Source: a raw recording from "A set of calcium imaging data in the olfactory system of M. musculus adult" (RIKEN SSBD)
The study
In vivo two-photon GCaMP imaging (Olympus FV1000) of the adult mouse olfactory system, from sensory neurons to mitral/tufted cells. The collection compares activity during nasal airflow and during odors at several dilutions; narrow strips were scanned at about 28 Hz to follow single sniff cycles.

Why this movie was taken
It is one trial of many, not chosen for what it shows. It films olfactory bulb glomeruli, inferred to be mitral/tufted cell dendrites; the GCaMP variant is not recorded. The odor, benzaldehyde 1:2000, is inferred from the file label; artificial sniffing, one cycle per 0.6 s, is also inferred. Stimulus times are not recorded; onset near 43 s is inferred from other sampled trials of the series. Both panels show the same 481 x 24 µm strip (0.66 µm per pixel, enlarged 3x). Top: fluorescence, lightly smoothed. Bottom: dF/F against the 36-41 s mean, 4 µm blur: black no change, red +30%, yellow +80%, white +150% or more, blue -25%, cyan -50%. 256 frames, 0.109 s apart, each averaging 3 scans, cover 36.0-63.9 s of a 70 s recording. No motion or bleaching correction; detector offset not subtracted.

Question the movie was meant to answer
Does fluorescence along this strip change during the trial, and if so where, when and in which direction?

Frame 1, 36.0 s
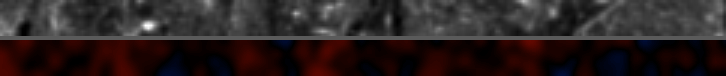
The strip crosses neuropil of the mouse olfactory bulb's input layer, probably the apical tufts of mitral and tufted cells filled with GCaMP. At 481 µm long it could cut through several glomeruli, though their borders are not clear here. In each glomerulus, axons of sensory neurons sharing one odorant receptor release glutamate onto these tufts. Depolarization and spiking let calcium in, and GCaMP brightens. Periglomerular and short-axon cells feed inhibition back within and between glomeruli, so an odor can excite some tufts and suppress others. Sensory neurons also respond to airflow pressure, so artificial sniffing alone can impose a rhythm. The trial asks how benzaldehyde changes that activity, and where.

The tissue is now in its pre-odor state, presumably with airflow cycling. Resting fluorescence shows mottled neuropil with a few bright compact spots, a thin oblique process that is probably a dendrite, and dark gaps that may be vessels or unlabelled cells. dF/F is only weakly and patchily positive, with small negative patches, and no glomerulus-sized domain stands out. This could be ongoing or sniff-linked activity, but a single frame, itself part of the baseline, cannot separate that from noise or slight tissue movement.

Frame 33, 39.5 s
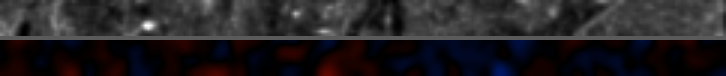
The tissue is at rest before the odor, yet most of its tufts already load and clear calcium once per presumed sniff. The far-end neuropil before the brightest compact spot crests every 0.6 s, near 36.7, 37.3, 37.9 and 38.5 s, by at most about +8%, and the dendritic tuft between the dark gap and the zone beside the oblique process mostly keeps the same beat. Sensory neurons respond to air pressure as well as odor, so artificial airflow is the likely driver.

Glomeruli keep slightly different phases: the tufts among the other compact spots crest about 70 ms before the far end. Shared tissue movement would shift everything together, and sideways jitter is far below 1 µm and lacks a strong 0.6 s beat, although movement in depth cannot be read here.

The tuft beyond the gap also behaves as a unit. It brightens by about +6% near 36.5 s while the neuropil beyond the oblique process dips, then sags to about -9% at 39.2 s. It spans about 95 µm, plausible for one mouse glomerulus, where shared sensory input and dendritic coupling could synchronise tufts. Nothing sustained or strong has begun.

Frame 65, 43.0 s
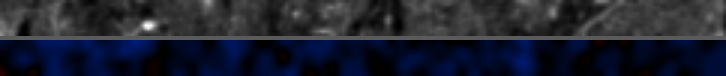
The neuropil keeps breathing calcium in and out with the presumed sniffs just before the expected odor, and no excitatory response has begun. Nearly the whole strip is weakly negative at 41.8 and 43.0 s, but these are troughs of the 0.6 s cycle: the far-end neuropil crests in between, near 41.5 and 42.0 s. Averaged over whole cycles, the tissue is only about 1-3% below its resting mean, too little to call suppression; slight bleaching or drift would suffice.

Near 40.7 s most tufts from the brightest compact spot onward are already at or just above baseline while the far end is still low, at about -5%. The far end therefore reaches its crest later in the cycle, as expected if each glomerulus follows airflow with its own delay.

The 95 µm tuft dims as a block to about -5% at 42.5 s, ending near the dark gap and beside the oblique process, beyond which neuropil stays near baseline. This supports glomerular borders at both ends.

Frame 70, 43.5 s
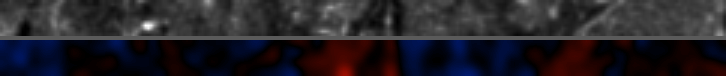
Tufts remain on their resting sniff rhythm until about 43.5 s, when one group starts to depart from it. The far-end neuropil brightens from 43.1 s, reaches about +5-10% at 43.2-43.3 s across roughly 100 µm, and is back near baseline by 43.5 s. This is the size and timing of its earlier 0.6 s crests, so it is probably ordinary airflow drive rather than a first odor response.

At 43.5 s the neuropil around the other compact spots brightens by about +5-15% up to the dark gap, while the 95 µm tuft beyond dips by a few percent. The sharp split strengthens the case for a glomerular border there. The dip is no larger than that tuft's usual troughs, so it need not be inhibition. The rise among the spots rests on one frame and could be a first odor-laden inhalation or a slight focal shift.

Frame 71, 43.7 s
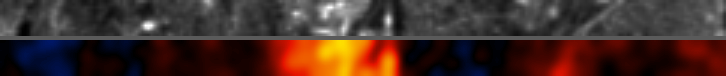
A strong excitatory response has started: the tufts on the compact-spot side of the dark gap load with calcium together, probably as one glomerulus whose receptor is driven by benzaldehyde. In about 0.1 s most of them climb from +15% or less to roughly +15 to +75%, the core to about +60%, across about 85 µm. The compact spots and the finer dendrites among them brighten in place, so a focal shift no longer explains the 43.5 s rise well; that was probably this response's leading edge. Glutamate from converging sensory axons likely starts the rise, with spillover and dendritic coupling helping to synchronise the tufts.

The response stops abruptly at the gap, firmly supporting a border there. Beyond it, the 95 µm tuft returns to near baseline rather than dipping further, which gives no support to lateral inhibition. Tufts beside the oblique process rise only to about +15-25%, perhaps a weaker second input. The far-end neuropil stays close to baseline, in the trough after its last sniff crest.

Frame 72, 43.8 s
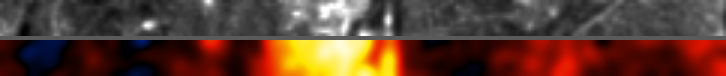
The driven glomerulus is still loading calcium, with entry into its mitral/tufted dendrites outpacing clearance and no plateau yet. In one 0.1 s step its core climbs from about +60% to +110%, reaching +130% or more in places, while the flank farther from the dark gap catches up from about +20-40% to +45-80%. Sensory glutamate is probably still arriving within the same presumed sniff, although GCaMP's own rise time also slows what we see.

The active territory widens by only about 10 µm on that flank, to some 90 µm, as its tufts cross into visible response. This fits a shared input rising everywhere better than a wave passing between glomeruli. At the gap, the border does not move, and the 95 µm tuft beyond stays at or below about +10% despite its neighbour's strong activity.

Tufts beside the oblique process rise a little further, to about +20-25%, consistent with a weaker second input. The neuropil at the far end is near baseline, so neither excitation nor inhibition is evident there.

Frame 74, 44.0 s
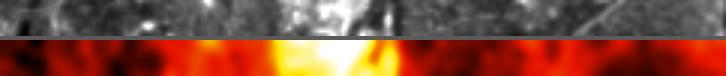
The odor response is spreading to more tufts, while the driven glomerulus slows its visible climb. Its brightest part passed about +150% at 43.9 s, where the dF/F scale saturates, so a plateau there cannot be judged. Its flank changes little in the last step, suggesting that calcium entry and clearance are approaching balance, and its border at the dark gap holds.

The neuropil between the brightest compact spot and this glomerulus, about 70 µm wide, now loads as a block, from near baseline to roughly +15% and then +25-35%. It lags the main response by about 0.2 s. Its fairly abrupt far edge suggests a second glomerulus with weaker or slower benzaldehyde input rather than scattered light from its neighbour, although spillover or shared excitation could contribute.

The 95 µm tuft rises only to about +10-20%. The far-end neuropil climbs to about +10%, on the beat of its 0.6 s rhythm and slightly above its resting crests. Neither shows lateral suppression, and ordinary airflow drive could explain much of both rises, with out-of-focus light possibly adding to them.

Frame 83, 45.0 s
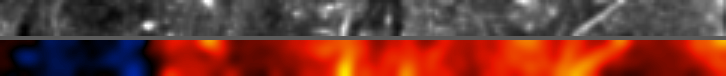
The strongly driven glomerulus is past its peak within a second of its onset, while weaker responses around it are still growing. Its tufts begin to ease at 44.1 s, then fall from above +100% to mostly +25-50% by 45.0 s, with one thin dendrite still near +80%. No separate second peak interrupts this fall, so sensory drive there has probably weakened through receptor adaptation or presynaptic inhibition, with calcium clearance and GCaMP decay shaping the slope.

Neighbouring tufts instead take further pulses. The block beside the brightest compact spot peaks at 44.1 s and again at 44.6 s, then eases to about +20-25%, with less contrast between its two parts. Beyond the gap, the 95 µm tuft steps up from about +15% to +30% at 44.5-44.6 s, and the tufts around the oblique process reach about +40%. Pulses about 0.5-0.6 s apart fit excitation renewed at each presumed sniff.

The far-end neuropil goes the other way: from its +10% crest at 44.0 s it sinks to about -5% by 45.0 s across some 85 µm, with a sharp edge beside the active stretch. Local inhibition or lost airflow drive is plausible, though the drop is still as small as its resting troughs.

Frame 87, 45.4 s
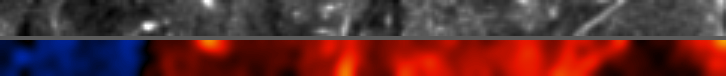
Excitation is draining from most of the strip after one more sniff-paced crest. The 95 µm tuft beyond the dark gap peaks at about +35% near 45.1-45.2 s and eases to about +20-25% by 45.4 s, while the glomerulus that responded first falls to about +10-25% and its thin dendrite drops from near +80% to about +50%. The tuft's crest comes one presumed sniff after its 44.6 s step, so it is still being driven. Its later start and slower fall fit a different receptor input or prolonged local excitation.

The stretch beside the brightest compact spot sinks to about +10%, so its response outlasted the main one only briefly. One compact structure there stays near +40%, but it lies at the strip's edge, where slight movement could mimic activity.

The far-end neuropil goes on sinking, to about -9%, and is now more uniformly low up to its sharp border. It falls while its neighbours are still raised, which favours a local loss of activity, from inhibition or weaker sensory drive, over a strip-wide dimming; drift in depth remains possible.

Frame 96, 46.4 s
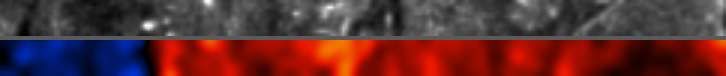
The glomerulus that responded first is being driven again: its tufts can still be recruited, so sensory adaptation is incomplete. Its core rises to about +30% near 45.7 s, falls to about +20% by 46.1 s, then climbs to roughly +35%, with parts above +50%, at 46.3-46.4 s. The two crests lie about 0.6 s apart, the same interval as the resting rhythm, which fits drive from successive presumed sniffs.

Tufts beside the brightest compact spot had fallen to about +7%, then join at 46.3 s and reach about +15-30%, together with a small bright structure at the strip's edge. Shared sniff drive or spillover could recruit both regions.

The 95 µm tuft shows only a small matching rise, from about +15% to +20%. The oblique process peaks near +45% around 45.7 s, then fades; calcium clearance or a slight focal shift could explain that. The far-end neuropil stays near -10%, with only a faint crest at 46.3 s. Its sniff-paced swings, obvious before the odor, have shrunk along with its mean, which suggests that its airflow-driven activity is being held down; whether by local inhibition or by weaker sensory input is not shown.

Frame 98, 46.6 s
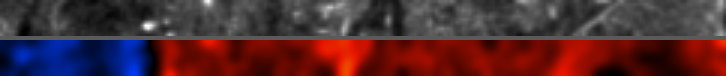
The renewed drive to the first-responding glomerulus is already waning, so the second rise was a brief pulse rather than a return to sustained excitation. Its core eases from about +35% to +25%, and the thin dendrite beside the dark gap stays highest, near +40%, as it did after the first response. That branch may receive stronger input or clear calcium more slowly than the finer tufts.

The flank away from the gap drops within 0.1 s to about +10%, then holds. Since GCaMP usually decays over several hundred milliseconds, calcium clearance alone may not explain so quick a step; noise or slight tissue movement probably contributes.

The 95 µm tuft slips only slightly, to about +10-15%, and tissue around the oblique process stays near +20%. The far-end neuropil dips from about -10% to -12%, deepest beside its fixed border at nearly -20%. It still moves faintly with the neighbouring pulse, so some sniff drive may persist beneath a lower mean.

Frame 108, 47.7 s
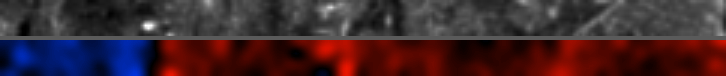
The first-responding glomerulus keeps receiving pulses of excitation, and the 46.6 s dip was the trough between two of them. Its bright dendrite beside the dark gap rises to about +45-50% at 46.8-46.9 s, eases by 47.2 s, recovers to about +40-45% near 47.4 s and sinks to about +20-25% by 47.7 s. With the peaks near 45.7 and 46.3 s, this gives a run of crests about 0.6 s apart, as expected of drive locked to presumed sniffs.

The strong signal now occupies only about 35 µm, while the flank that joined the first response stays near +5-15%, so most of its tufts are now only weakly driven.

Tufts around the oblique process rise and fall in step, and the 95 µm tuft drifts down to about +5% as calcium clears. The far-end neuropil follows the same beat, becoming slightly less negative near 46.9 and 47.5 s, but each crest reaches only about -8%. Its swings are less than half as large as before the odor. A shift of focus could lower the mean, but this combination fits reduced airflow drive or local inhibition better.

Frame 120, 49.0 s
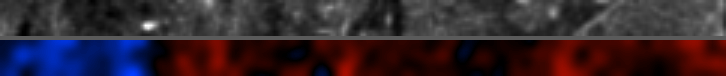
The first-responding glomerulus still receives a pulse at each presumed sniff, but each leaves less calcium behind. Its bright dendrite beside the dark gap climbs to about +40% at 48.1 s, falls by 48.4 s, recovers to about +25-30% near 48.7 s and is in the next trough, near +10-20%, at 49.0 s. Most of the core is then only about +5%. The shrinking size probably reflects receptor adaptation, presynaptic inhibition or fading odor. The pulses also crest about 0.1 s later in the sniff cycle than this glomerulus did at rest, when it led its neighbours. The odor has therefore probably changed when in the sniff its dendrites are most active, as well as how strongly.

Tufts around the oblique process stay near +10-20% and at 49.0 s match the first responder, so their weaker excitation is longer-lasting. The 95 µm tuft eases from about +10% to +3%.

The far-end neuropil stays near -10 to -13%, almost -20% beside its border, with only weak crests such as one at 48.7 s. Sustained inhibition or reduced sensory drive fits this better than drift, which should not single out its sniff rhythm.

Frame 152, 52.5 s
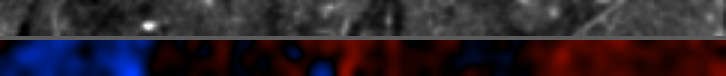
The first-responding glomerulus settles into low but steady sniff-paced activity rather than returning to rest. Its core crests at about +10-13% roughly every 0.6 s, with no further decline and even a slight gain after 51.5 s, and its thin dendrite beside the dark gap crests near +20%. At 52.5 s the core is between crests, near +6%. Adaptation has therefore reached a plateau at which the odor still drives some calcium entry each presumed sniff. A compact structure near the brightest spot flares to about +25% at 51.3 s, but it sits at the strip's edge and is gone by 52.0 s, so movement could mimic activity.

The 95 µm tuft dips to about -4% at 50.8 s, then recovers to near zero. Dips this small also occurred before the odor, so they need not be evoked inhibition.

Tufts around the oblique process hold near +10%, and the far-end neuropil near -11%, with its sniff swings still less than half their resting size. A stable mean over several seconds does not suit bleaching or progressive drift, and the sharp border does not suit tilt, so lasting suppression of airflow-driven activity is the better reading.

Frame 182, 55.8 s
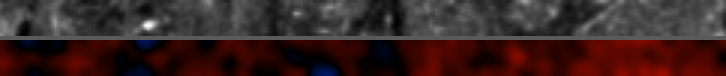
The far-end neuropil is abruptly released from about ten seconds of depression, and the first responder's activity ends at nearly the same time. The far end averages about -12% through 55.6 s, then climbs to about +3% within 0.2 s across roughly 100 µm, erasing the sharp border. The 95 µm tuft rises with it, from about -5% to +8%. Meanwhile the first responder's dendrite, which had still crested each presumed sniff until 55.1 s, sinks from about +13% on average to +5%, and the tufts around the oblique process fall from about +12% to +5%.

Excitation ending in one set of tufts as suppression lifts in another is what odor offset would produce. The offset time is not recorded, but in a separate trial of this strip with increased airflow the responses also end near 56 s. In that trial the far end and the 95 µm tuft are the most strongly driven domains, so both probably carry airflow-driven activity that the odor had been holding down. Bleaching cannot reverse in 0.2 s. A sudden change in depth could, but it would have to coincide with the end of the stimulus.

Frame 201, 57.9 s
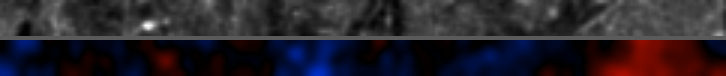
The far-end neuropil has regained its sniff rhythm in full. It crests at about +5-9% near 55.9, 56.5, 57.1 and 57.7 s and falls to about -3% in between, so its swings are back to, or slightly above, their resting size after being cut by more than half during the odor. Its low value at 57.9 s is simply the next falling phase. The 95 µm tuft rises and falls with it, from about +10% at 55.9 s to smaller later crests. Renewed loading and clearing of calcium at each presumed sniff is what airflow drive to released dendrites would give. Tissue sideways jitter does not follow this beat, although depth cannot be checked.

The first responder now sits slightly below its pre-odor level, at about -2 to -4%, with some spots near -15% at 57.9 s. Its cells may be less active after the response, through adaptation or lingering inhibition, but slight bleaching or drift would look the same.

Only the tufts beyond the oblique process stay raised, near +10-15%, suggesting lasting local excitation or a slow local offset.

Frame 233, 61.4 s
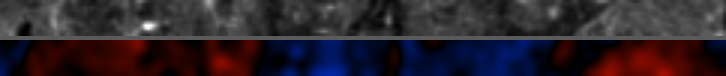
The neuropil keeps its resting sniff rhythm while slower offsets differ between domains. The far-end dendrites crest every 0.6 s at about +4-9%, highest at 60.1 and 60.7 s, and dip to or below baseline between crests, so moments such as 59.1 s are troughs and the mean stays only slightly positive. Ordinary airflow drive, free of suppression, explains this without a new event. By 61.4 s, tufts between the brightest spot and the first responder are raised too, by about +6%, reaching +12% in places.

The first responder stays near -4 to -6% without visible recovery, and the 95 µm tuft near -3 to -6%, with weak sniff swings in the first. Adaptation, lingering inhibition or mild bleaching could hold them there.

Tufts beyond the oblique process behave differently: they dip to about +6% at 58.4 s, then swell to about +12%, locally +20%, at 60.2-60.8 s. This change is slower than the sniff and confined to that stretch, so it is not a fixed offset; slow local excitation or a small local focal shift could produce it.

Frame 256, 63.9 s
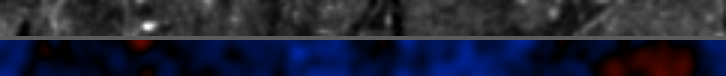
The neuropil is close to rest again, with airflow still pacing its calcium. The far-end dendrites crest at about +4-7% near 61.9, 62.5, 63.0 and 63.7 s and dip to about -3% between, so their apparent losses at 62.3 and 63.5 s are troughs of the sniff cycle. Tufts beyond the oblique process ease from about +9% to +3%, their slow excess nearly gone.

The first responder stays near -3 to -8%, and the 95 µm tuft reaches about -10% at 63.5 s. Lingering inhibition is possible, but tissue in the airflow trial also ends below its starting level, so this late loss is not specific to odor; bleaching or reduced activity after any strong drive fits as well.

The trial therefore holds two well-supported responses. One presumed glomerulus was strongly excited from about 43.5 s, then pulsed with each presumed sniff until about 55 s. The far-end neuropil lost about 10% of its signal and more than half its sniff rhythm over the same period and recovered both abruptly at 55.7 s. Suppressed activity is the likely reading of the second; its mechanism is not shown.

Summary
In an olfactory bulb glomerulus, sensory axons sharing one receptor drive mitral/tufted dendrites, whose calcium entry brightens GCaMP, while local interneurons restrain them. Before the odor, most tufts already rose and fell by a few percent every 0.6 s, the presumed sniff interval, with phases differing by up to about 70 ms between domains. From about 43.5 s, roughly 85-90 µm of tufts loaded calcium together, locally passing +150% at 43.9 s and stopping sharply at a dark gap, as expected of one glomerulus. By 45.0 s they had mostly fallen to +25-50%, probably through weakened drive and calcium clearance. Smaller pulses, one per 0.6 s, then continued until about 55 s, with core crests levelling off near +10% from 49 s.

Neighbouring tufts rose later and less, including a 95 µm tuft beyond the gap that stepped up at 44.5 s. Far-end neuropil crested at 44.0 s, then sank over about 2 s to about -10%, and its 0.6 s swings shrank by more than half. Both recovered at 55.7 s, just as the first responder's pulses ended. Afterwards the strip returned to its resting rhythm, with a slow local rise beyond the oblique process until about 62 s.

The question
Yes. Fluorescence increases in one presumed glomerulus beside the dark gap: near baseline at 43.0 s, strongly raised at 43.7-44.5 s, then pulsing with falling size until about 55 s. Broader, weaker rises accompany it, mostly at 44-48 s. Fluorescence decreases in the far-end neuropil, to about -10% on average and -20% beside its border, from about 45 to 55.6 s. The loss of its sniff rhythm, its sharp border and its recovery within 0.2 s argue against bleaching and gradual drift; sideways movement stays below 0.4 µm, but a change in depth cannot be excluded. In a trial of increased airflow on the same strip, the far end and the 95 µm tuft are the most strongly driven domains, the first responder rises much less than it does here, and the responses end near 56 s. That places the stimulus between about 43.5 and 55.6 s and favours benzaldehyde as the cause of the first responder's large peak, although one odor trial without recorded stimulus times cannot prove it. The uncorrected detector offset makes the percentages approximate.

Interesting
1. Excitation in one domain and suppression in another end within about half a second. The suppressed domain is one that airflow drives, so benzaldehyde probably holds down airflow-driven activity there. I am fairly confident of suppressed activity, not of its mechanism: elsewhere in the mouse bulb, suppressed mitral/tufted calcium nearly always came with reduced glutamate input, giving little evidence for lateral inhibition (PMC8059884). Imaging sensory axons or glutamate in the same glomerulus, with GABA receptor blockers and a calcium-insensitive red marker, would separate lost input, inhibition and depth change.

2. The first responder peaks within about half a second, then settles to a small steady pulse per presumed sniff. Receptor adaptation or presynaptic inhibition could do this. Confidence in the decline and in the 0.6 s pacing is high, in the cause low. Blocking GABA-B receptors and varying sniff rate would test it.

3. At rest the first responder crests about 70 ms before the far end. At 45.5-49 s its pulses come about 0.1 s later in the cycle, and after the odor the lead returns; in the airflow trial it keeps its lead. Odor may thus shift the timing of glomerular activity within the sniff. Confidence is moderate, since this is one trial and the decaying response can bias timing. Repeats aligned to recorded airflow, across odors and dilutions, would test it.

